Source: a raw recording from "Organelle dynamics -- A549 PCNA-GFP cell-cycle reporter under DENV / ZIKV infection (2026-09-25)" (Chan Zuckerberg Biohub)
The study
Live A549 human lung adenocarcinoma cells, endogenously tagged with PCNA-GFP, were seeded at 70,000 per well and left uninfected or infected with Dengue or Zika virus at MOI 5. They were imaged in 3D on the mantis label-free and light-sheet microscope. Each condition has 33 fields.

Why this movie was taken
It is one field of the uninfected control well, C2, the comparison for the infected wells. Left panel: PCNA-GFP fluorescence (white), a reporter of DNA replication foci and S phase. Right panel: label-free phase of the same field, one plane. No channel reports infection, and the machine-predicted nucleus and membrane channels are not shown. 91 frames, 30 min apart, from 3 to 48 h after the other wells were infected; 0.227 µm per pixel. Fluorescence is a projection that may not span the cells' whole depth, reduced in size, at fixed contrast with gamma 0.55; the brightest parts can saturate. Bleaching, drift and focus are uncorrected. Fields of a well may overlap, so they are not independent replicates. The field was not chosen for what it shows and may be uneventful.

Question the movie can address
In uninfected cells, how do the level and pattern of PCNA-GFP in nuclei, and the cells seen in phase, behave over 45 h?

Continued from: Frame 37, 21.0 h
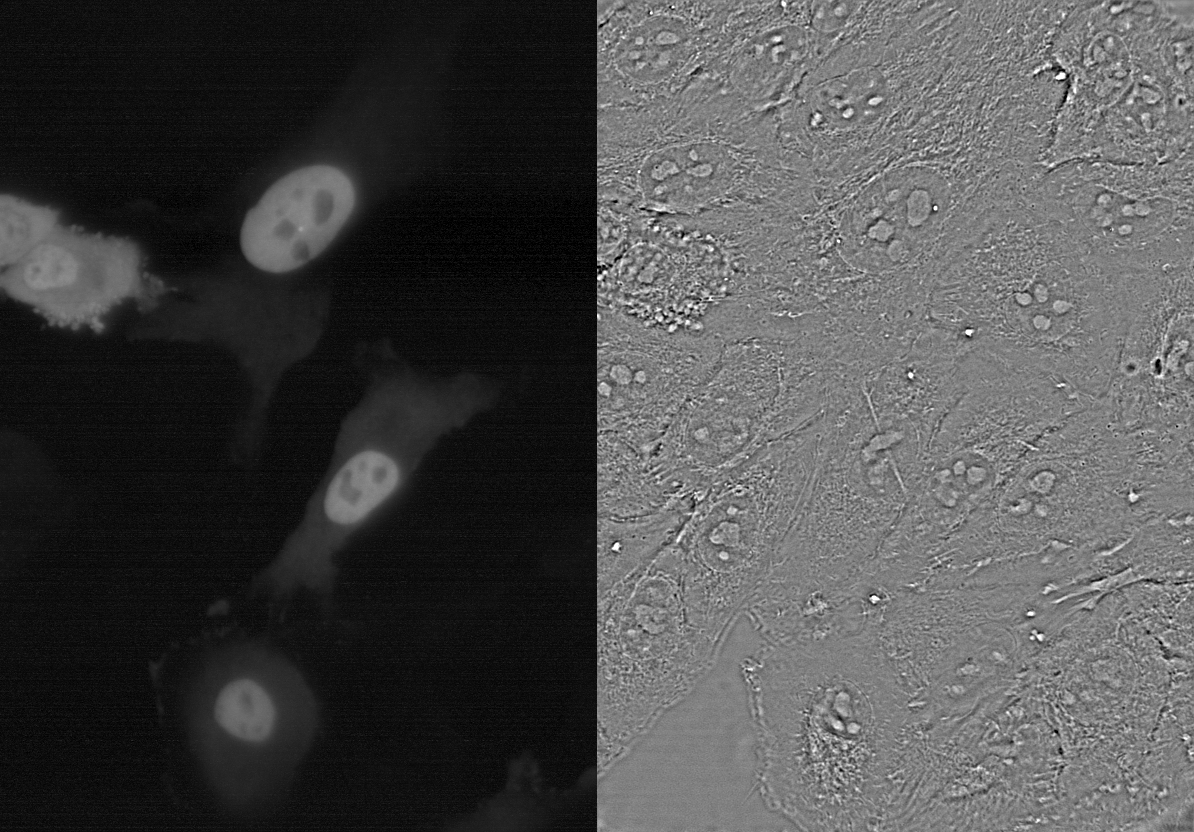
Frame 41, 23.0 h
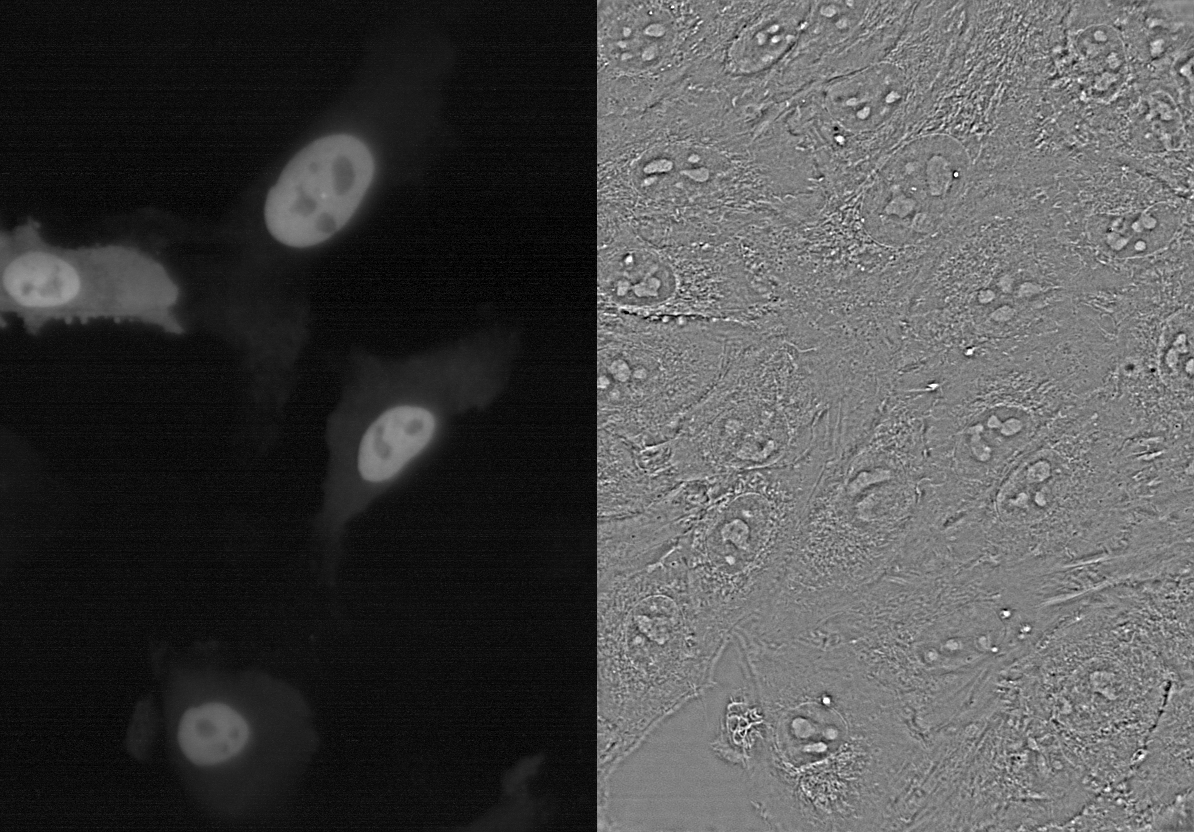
The edge cell's daughters move from mitotic exit into early G1, while the other tagged nuclei stay out of S phase. The daughter still in view stops most of its blebbing by 21.5 h, and its flat nucleus and nucleoli are clear in phase by 22.0 h. Its nucleus grows into a smooth oval by 23.0 h and outshines the cytoplasm more strongly, consistent with continued import and chromatin decondensation. Considerable PCNA remains cytoplasmic 2.5 h after division, so import trails envelope reassembly. The cell elongates with a broad leading end, as its sister leaves the field.

The lower cell's daughters remain focus-free after about 5 h of G1. The crawling one keeps advancing as its rear narrows. Its sister folds a lamella into a ruffled mass beside the open gap at 23.0 h; faint PCNA-GFP there suggests that the mass is this cell's own cytoplasm.

The large nucleus shows neither S phase nor mitosis after 20 h, favouring long G1 or arrest, while its tail keeps fading, probably through retraction or thinning.

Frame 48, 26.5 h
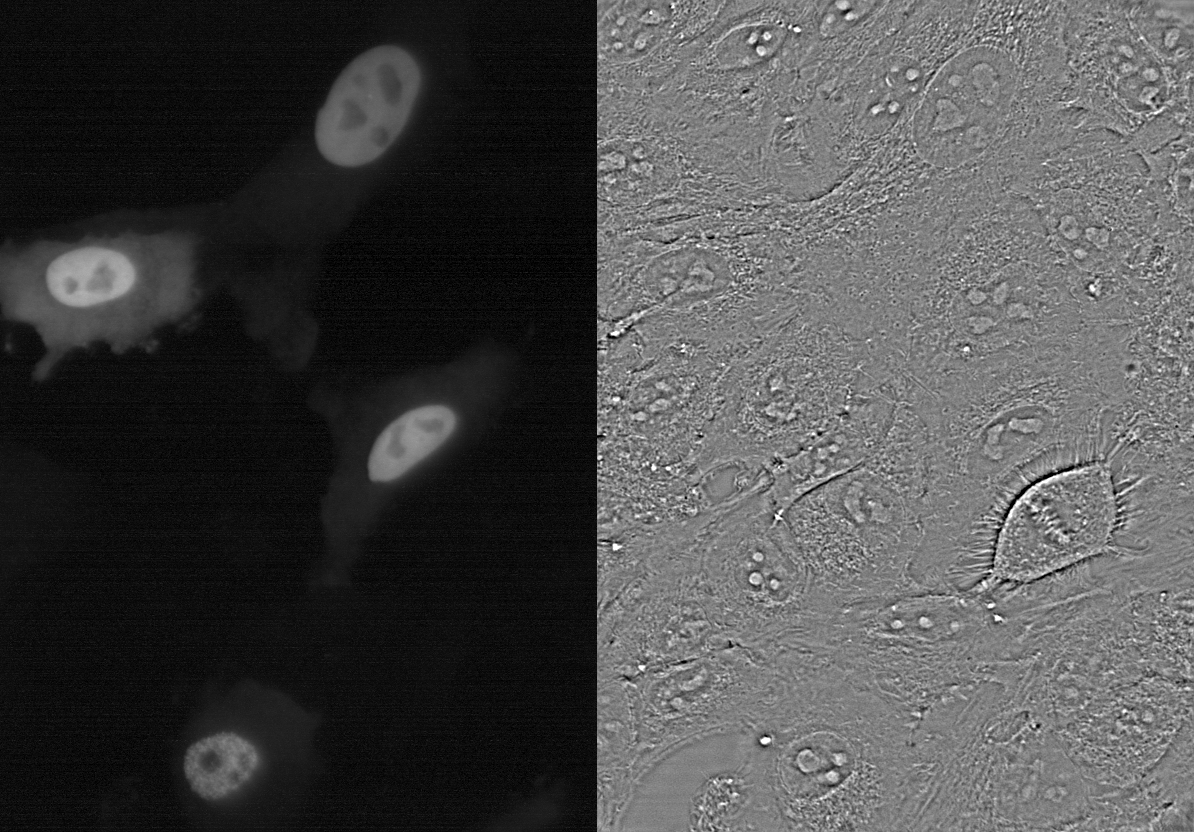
The lower cell's stay-in-place daughter starts replicating its DNA. Its PCNA is smooth at 24.0 h and broken into bright clumps throughout the nucleoplasm, sparing the nucleoli, at 24.5 h, as diffuse clamps are loaded at firing origins. G1 thus lasted about 6.5 h. The clumps look finer and more numerous by 26.5 h, though focus may contribute. Its crawling sister still lacks foci about 8.5 h after division, so sisters with a shared history have diverged in G1 length.

The edge cell's daughter also remains in G1, with much PCNA still cytoplasmic, although the nucleus keeps gaining on it; the cell spreads and extends a frayed protrusion that largely retracts within half an hour.

The large nucleus continues the slow dimming that began around 10 h, now to less than half its signal then, at nearly constant size and edge sharpness, while its tagged neighbours do not dim. Bleaching or focus alone is therefore unlikely; falling PCNA, which marks cell-cycle exit in several other PCNA-tagged lines but not in HeLa (PMC5464964), could explain it, though weaker illumination near the field margin may add. Its tail persists as a broad lobe, so it has not simply retracted.

GFP-dark cells divide in a burst. Several round up at 24.0 h, and by 24.5 h one pair is cleaving and another has separated; more are rounded at the margins at 25.5 h. One near the crawler loses its nucleoli by 26.0 h and is thick and tethered by 26.5 h, its central band probably a metaphase plate.

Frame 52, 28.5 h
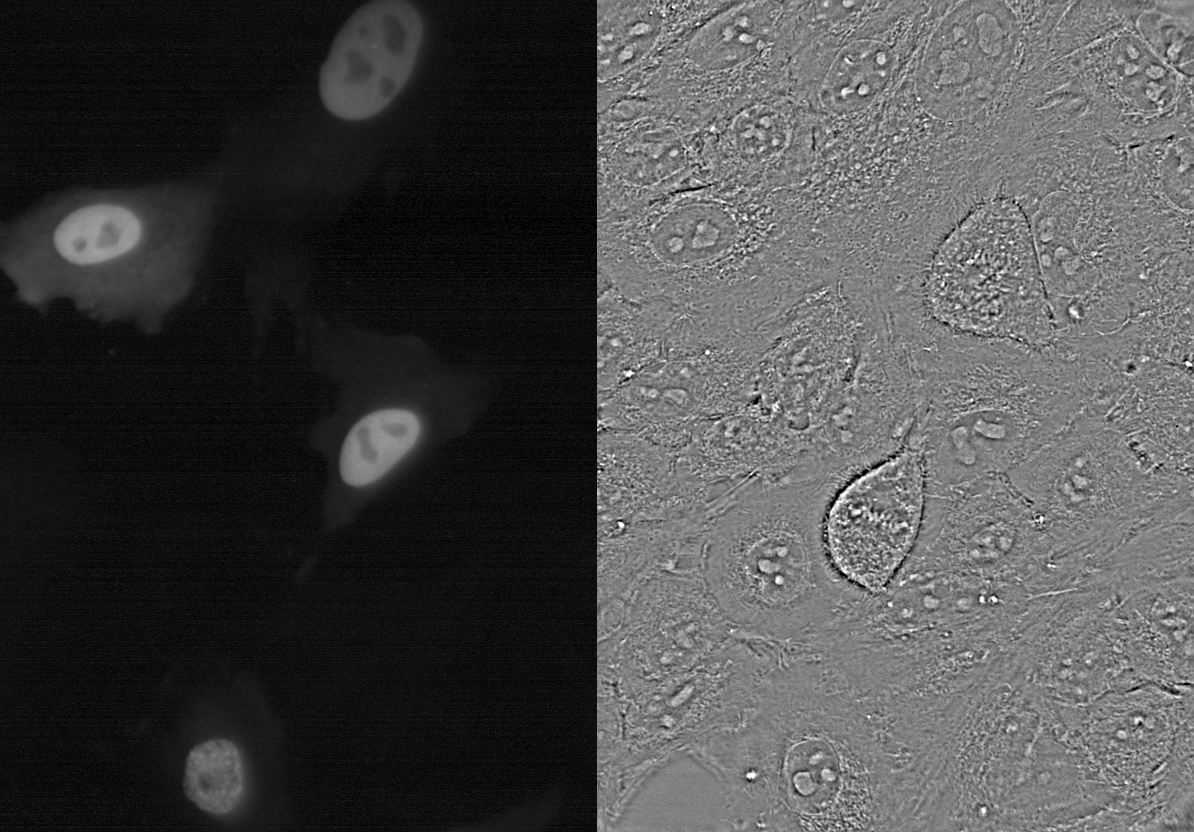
Untagged neighbours divide in quick succession. The tethered cell with the presumed metaphase plate is flat again by 27.0 h, and small nuclei with nucleoli later occupy its site, supporting that reading. Two more GFP-dark cells are rounded at 27.0 h, one with a plate-like band. Both are flattening daughter pairs at 27.5 h, and nucleoli return in at least one pair by 28.0 h. Another loses distinct nucleoli around 28.0 h and is rounded with a probable metaphase plate by 28.5 h. A fifth is contracted and granular without clear nucleoli, probably entering mitosis. This clustering may be chance.

The stay-in-place daughter remains in S phase; its PCNA texture is finer and lower in contrast, so progression and defocus cannot be separated. Its crawling sister is still focus-free about 10.5 h after division, and the edge cell's daughter after 8 h, so G1 length varies widely. The crawler broadens its front while its rear tapers.

The large nucleus stays smooth as it nears the field edge, while its cell's lobe thins into faint strands, probably by spreading or retracting.

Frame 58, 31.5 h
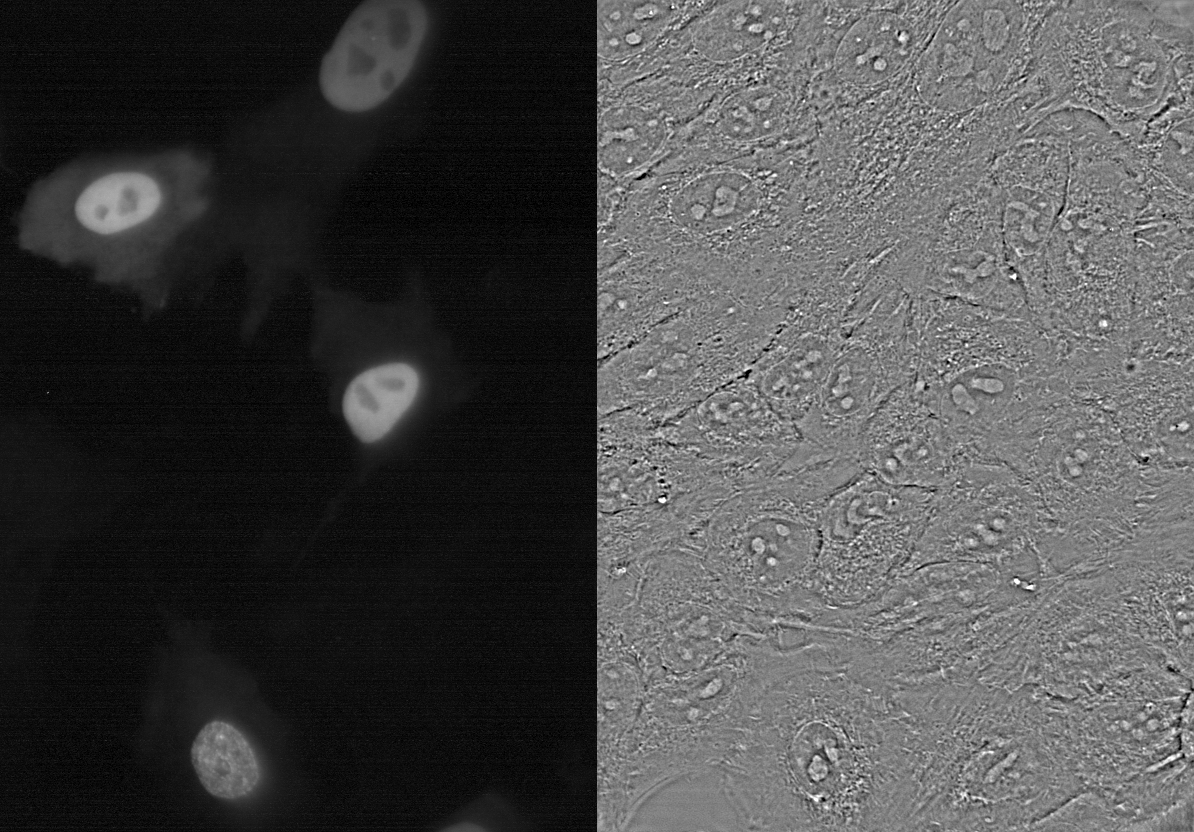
The two cells caught in or entering mitosis both divide, supporting the earlier mitotic readings. The tethered cell with the metaphase plate has become two rounded daughters by 29.0 h, so anaphase and cleavage fell within half an hour. The daughters re-flatten more slowly, with nucleoli evident by 31.5 h. The granular neighbour is also split by a sharp boundary at 29.0 h, and nucleolated nuclei later flank it. All these dividing cells are GFP-dark, and none remains clearly rounded at the end.

The stay-in-place daughter is still replicating 7 h after its foci appeared. Its nucleus enlarges by about a tenth into an oval and its PCNA signal rises by roughly a third, with fine puncta inside and along part of its rim, possibly approaching mid S phase.

Its crawling sister remains focus-free about 13.5 h after division, roughly twice the replicating daughter's G1, while its rear draws into a thin, fading strand. The edge cell's daughter is still in G1 after 11 h. Its nuclear PCNA has climbed from about twice to about 4.5 times the cytoplasmic signal since shortly after division, so import has continued slowly; the crawler reached more than 6 times by a similar age, so this cell still holds an unusually large cytoplasmic share. The large nucleus stays smooth. Another tagged nucleus is entering at the lower margin, its phase unclear.

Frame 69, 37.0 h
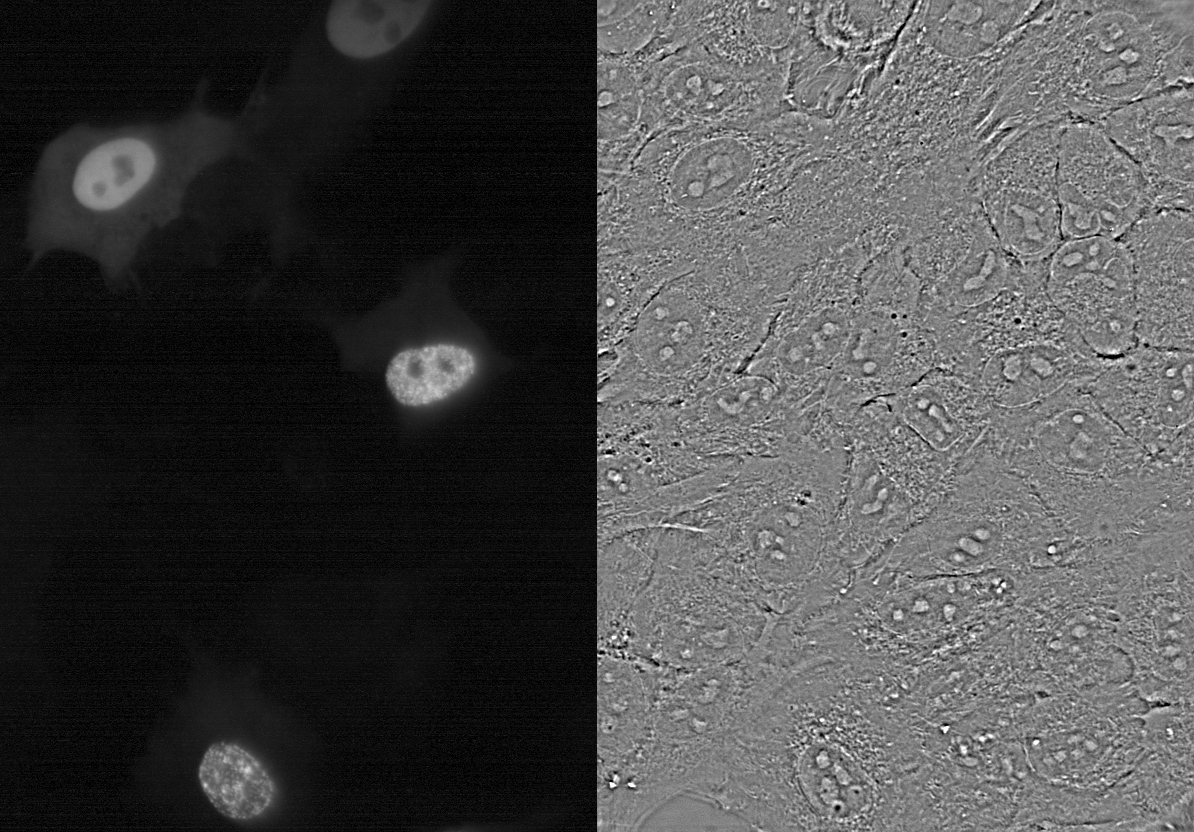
The crawling sister finally leaves G1 and starts replicating its DNA. Its PCNA is still smooth at 32.5 h, shows the first scattered small specks at 33.0 h, and by 33.5 h is concentrated in bright clumps throughout the nucleoplasm outside the nucleoli, as clamps load at firing origins. Its G1 lasted about 15 h, more than twice its sister's 6.5 h, so it was delayed rather than arrested. By 37.0 h the clumps have given way to finer, more numerous foci, repeating its sister's sequence and suggesting this is a real early S pattern rather than focus. Its trailing strand is also gone.

The stay-in-place daughter remains in S phase after 12.5 h. By 37.0 h its PCNA is gathered into brighter, discrete foci, probably as later-replicating heterochromatin takes over. The tagged nucleus at the lower margin also carries replication foci from 33.5 h, most clearly at 34.5–35.5 h, before it slips out of view.

The edge cell's daughter is still focus-free after 16.5 h. Its nucleus has enlarged, but its PCNA signal has fallen by over a fifth since 31.5 h and nuclear enrichment has stopped rising. The large nucleus also remains smooth as it leaves the field.

Among GFP-dark cells, one has cleaved into two rounded daughters at 32.5 h that are re-flattening by 33.5 h. Another is rounded with a plate-like band at 34.0 h and cleaves by 34.5 h. One more is contracted at 37.0 h, possibly for mitosis.

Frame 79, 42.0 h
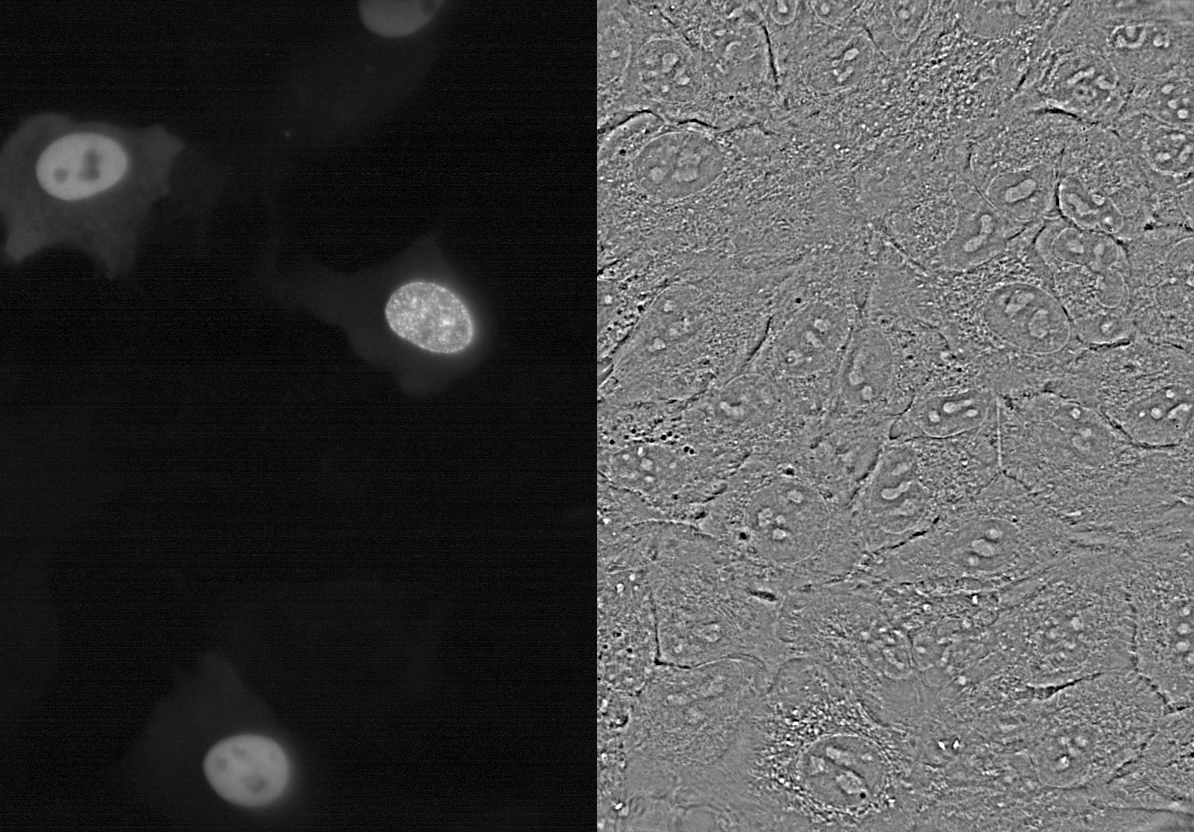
The stay-in-place daughter finishes S phase and enters G2. Its PCNA gathers into coarse, bright clumps at 38.0 h; by 38.5 h the nucleus is smooth apart from specks, with none evident by 39.0 h. This repeats its mother's abrupt shutdown, probably as clamps are unloaded from the last heterochromatin. Its S phase lasted about 14 h. By 42.0 h it has spent about 3–3.5 h in G2, close to its mother's whole G2, but has intact nucleoli and no cytoplasmic PCNA flood to indicate mitosis.

The crawling sister remains in S phase after about 9 h. Its nucleus enlarges, and PCNA increasingly outlines its rim from 41.0 h, suggesting that peripheral heterochromatin is now replicating in mid S.

The edge cell's daughter is still focus-free after 21.5 h, longer than the crawler's 15 h G1, so a very long G1 or quiescence is plausible. The large nucleus also stays smooth.

GFP-dark cells contract or round up at 39.0–41.0 h, one within the layer at 39.0 h and others near the margins, probably for mitosis, so the near-continuous layer has not visibly stopped division.

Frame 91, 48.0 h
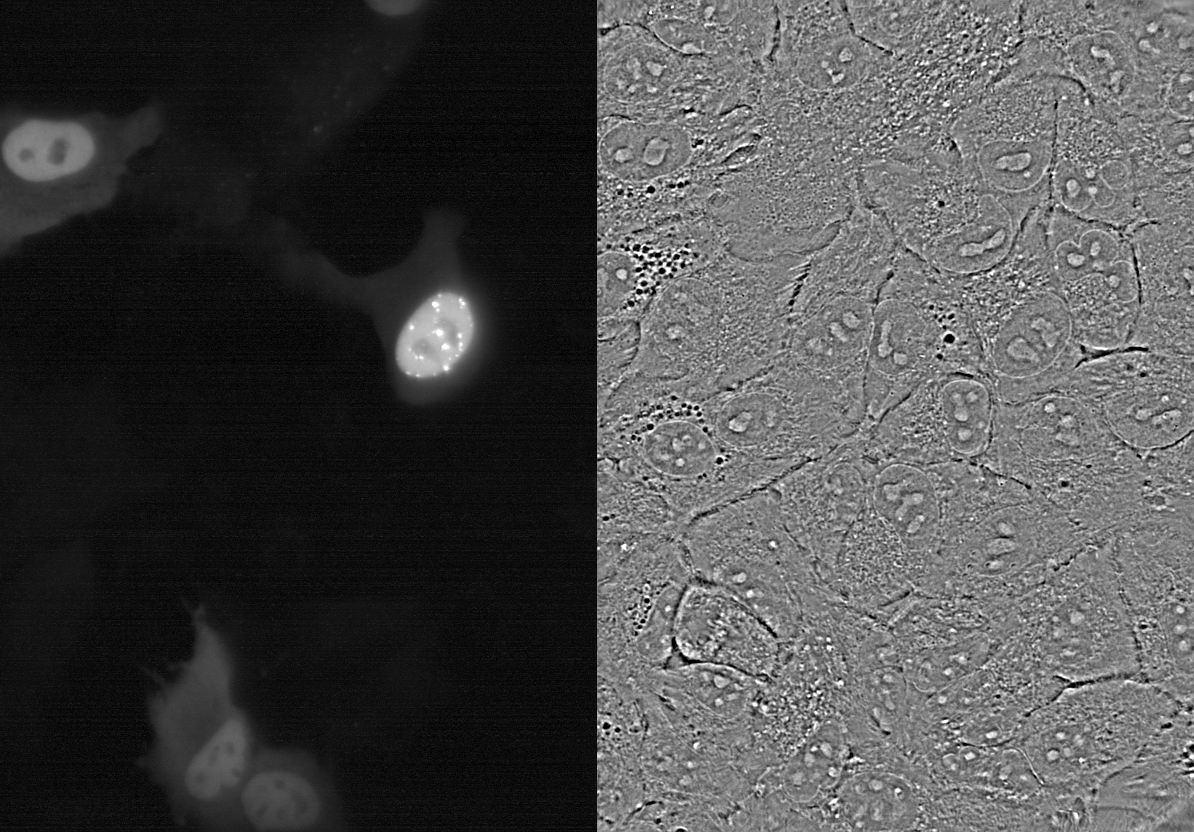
The stay-in-place daughter divides, completing a full cycle about 27.5 h after its own birth. Its PCNA is still nuclear around nucleoli at 44.5 h. By 45.0 h it fills a rounded cell evenly except for a dark line, probably the metaphase plate, showing that the nuclear envelope has broken down. By 45.5 h it is two cells, which re-spread with ragged edges by 46.0 h. By 48.0 h their nuclei again outshine the cytoplasm around dark nucleoli, so import has resumed. This G2 lasted about 6 h, so its mother's 3.5 h is not a fixed value.

The crawling sister nears the end of S phase. Its rim and fine puncta give way to coarser foci at 46.0 h, large clumps at 47.0 h and a few bright spots in a smooth nucleus at 48.0 h, as clamps probably unload from the last heterochromatin. Its S phase, about 15 h, nearly matches its sister's 14 h, so their asynchrony arose mainly in G1.

The edge cell's daughter remains focus-free after 27.5 h, and its nuclear PCNA is down by about a third from its level at 31.5 h. In several other PCNA-tagged lines, though not HeLa, falling PCNA marks cell-cycle exit (PMC5464964), so quiescence or arrest is favoured, although bleaching and uneven illumination could contribute.

A GFP-dark cell contracts at 44.0 h and is blebbing and re-spreading at 44.5 h, a probable division; another is contracted at 48.0 h.

